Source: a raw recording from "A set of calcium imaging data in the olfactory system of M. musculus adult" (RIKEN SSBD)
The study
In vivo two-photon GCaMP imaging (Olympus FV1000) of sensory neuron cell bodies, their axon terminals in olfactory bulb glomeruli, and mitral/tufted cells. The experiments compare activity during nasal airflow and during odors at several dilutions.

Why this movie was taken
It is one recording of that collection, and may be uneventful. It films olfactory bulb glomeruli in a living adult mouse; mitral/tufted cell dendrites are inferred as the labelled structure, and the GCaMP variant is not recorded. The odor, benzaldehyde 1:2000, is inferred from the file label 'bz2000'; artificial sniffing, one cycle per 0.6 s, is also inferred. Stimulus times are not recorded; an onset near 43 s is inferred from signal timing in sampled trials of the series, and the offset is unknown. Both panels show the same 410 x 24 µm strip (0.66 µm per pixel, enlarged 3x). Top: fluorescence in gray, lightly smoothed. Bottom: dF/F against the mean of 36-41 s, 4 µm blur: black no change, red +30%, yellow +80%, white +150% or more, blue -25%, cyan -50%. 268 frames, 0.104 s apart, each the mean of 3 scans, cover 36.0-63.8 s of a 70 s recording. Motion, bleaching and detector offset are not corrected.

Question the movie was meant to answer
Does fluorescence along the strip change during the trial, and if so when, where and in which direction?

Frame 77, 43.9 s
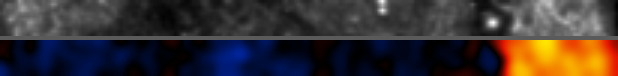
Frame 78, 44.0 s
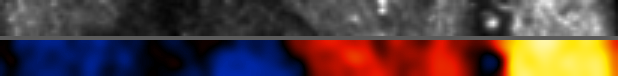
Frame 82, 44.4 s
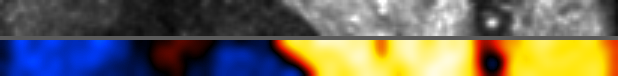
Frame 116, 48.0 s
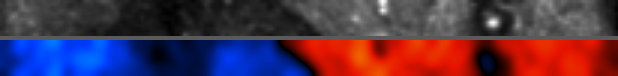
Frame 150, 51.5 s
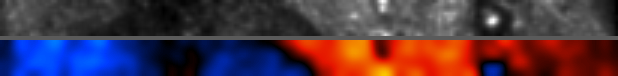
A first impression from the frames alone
Amplitude rank of two glomeruli reverses twice within one odor presentation while their firing order stays fixed. Frames: after starting first, the far-end glomerulus is overtaken by its neighbour at 44.2-44.7 s (about 115% against 138%). It has the higher peaks again from about 45.2 s to about 49 s. By 51-55 s the neighbour is stronger, cycling between about 25% and 50% while the first falls to highs of 28%. The first still leads on each sniff. Inference: latency, initial gain and adaptation are set separately, for example by receptor latency, sensory adaptation and periglomerular feedback. A readout based on relative amplitude would change its answer during one odor, whereas one based on order would not. A single rate of sensory adaptation cannot give both time courses.

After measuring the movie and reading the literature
Two odor-driven glomeruli swap strength but keep order
In one 12-second odor trial in one mouse, the later-firing of two neighboring smell-processing spots was briefly the stronger, then the weaker for about 5 seconds, then the stronger again, while the other spot peaked first on all 20 sniffs; why is untested, and spots that adapt at different rates are already known.

One trial cannot show that this repeats, and no other odor movie was available. Within the trial, the first reader's measurements hold. The far glomerulus peaks before its neighbour on 20 of 20 sniffs. The neighbour has the higher peak on sniffs 1-2, far on 3-11 and the neighbour on 12-20. Taken singly, 1 of the first 2 sniffs, 6 or 7 of the middle 9 and 7 of the last 9 exceed spatial bootstrap limits.

Several measurements narrow the claim. The first crossing rests on sniff 2; sniff 1 is unresolved, within what 0.104-s sampling could remove from a peak, and its cycle mean favours far. The late reversal is mainly tonic: by trough-to-peak size the neighbour wins on only 3 of 20 sniffs. The order is fixed, but the peak lag lengthens from 0.15 to 0.19 s; the fitted phase lag stays at 0.16-0.17 s. Small blocks within the two glomeruli show the pattern in 157-165 of 180 pairings, not all.

Could processing have made it? The frames are means of three scans, smoothed, from an uncorrected strip, and color clipping lowers the neighbour's first peaks. The two baselines are almost equal, so an unknown black level cannot reorder them. Offset, drift, lateral shift, crosstalk and surround corrections leave the early middle and late ranks in place. Sampling could explain the sniff 1 difference but not the middle and late periods. Repeated or hidden axial motion cannot be fully excluded.

What is seen is two different time courses. Far decays over 5-7 s; the neighbour falls in about 0.6 s to a plateau that creeps up. One shared linear decay fails. Separate setting of latency, gain and adaptation is not shown: a common adaptation process acting through different affinities, or inhibition that relaxes, would also fit. Two left-hand glomeruli are suppressed during the odor, making inhibition plausible but untested.

In the airflow movie of the same field the neighbour is excited and far is suppressed. The neighbour's plateau may therefore contain airflow drive. The pre-odor rhythm does not settle this: its lag is longer, 0.235 s, and far may be inverted.

The nearest paper opened, PMC8059884, reports glomerulus-specific adaptation and relative patterns changing over repeated sniffs; PMC8474650 reports different degrees of adaptation in mitral/tufted output. What remains is one clean pair with two peak crossings and unchanged order. The probable source paper could not be opened; from memory, stable phase against labile rate is its theme. A consequence for odor readout cannot be judged from two glomeruli.

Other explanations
1. Display, offset, drift, crosstalk or focus artefact for the whole pattern: 0.03. For: no motion correction, color clipping, narrow strip. Against: two readouts and the checks in checks. Axial focus was judged only from a landmark's brightness.
2. The first crossing alone comes from sampling, calcium accumulation or sensor differences: 0.2. For: resolved on 1 of 2 sniffs; sniff 1 difference is within possible sampling loss; cycle mean and short-tau deconvolution favour far on sniff 1. Against: on sniff 2 the neighbour leads in peak, in mean and at all five tested taus.
3. A slow tonic rise in the neighbour makes the second crossing: 0.15 as main cause. For: trough-to-peak sizes converge rather than reverse, and the neighbour rises again at 59-63 s. Against: it falls to about 10% by 56.4 s when the odor response ends; the corrected mean remains 61 against 33.
4. Lateral or feedback inhibition that cuts the neighbour early and relaxes as far adapts: 0.3 as a contributor. For: the two left glomeruli are suppressed over the same period and one slowly recovers. Against: untested; receptor adaptation with different affinity also fits.
5. One shared linear decay: rejected by the fits. One shared adaptation rate passed through different saturation or affinity is not excluded, so the reader's statement that a single rate 'cannot' do it is too strong.

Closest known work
Nearest opened: PMC8059884 (Moran et al 2021). Glutamate onto mitral/tufted dendrites adapts, facilitates or persists differently between glomeruli for one odor; 'the relative patterns of glutamate signals across glomeruli changed from their initial pattern over repeated sniffs'; calcium time courses match glutamate. Same: relative strength changes within one odor. Left as new here: one pair whose peak rank crosses twice over 12 s with the sniff order unchanged, in one trial.
PMC8474650 (Storace and Cohen 2021, opened): mitral/tufted output of different glomeruli shows 'quite different degrees of adaptation', with little in receptor input. Differs: repeated pulses, no sniff order in the passages read.
PMC4585128 (opened): glomerular habituation after 30 s odor attributed to receptor neurons; no rank or order in the passages read.
PMC11908152 (opened): mitral/tufted glomeruli against concentration, including benzaldehyde; no within-odor rank in the passages read.
PMC12236928 (opened for two words, no match; abstract): earliest glomeruli represent identity across concentration.
Iwata et al 2017: not opened.

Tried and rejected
Rejected as causes of the whole pattern: clipping, gamma and black-level offset; lateral shift; post-odor baseline drift and sensor decay; gap light, mutual crosstalk and surround suppression. Rejected as a description: a zero-offset exponential for the neighbour. Not upheld: a double reversal in trough-to-peak size (3 of 20 sniffs favour neighbour); a constant peak lag (it lengthens by about 0.04 s); a clear first-sniff advantage. Not testable here: repeats, dilutions, mechanism, axial focus beyond the landmark's steady brightness (0.329-0.337 through the odor).

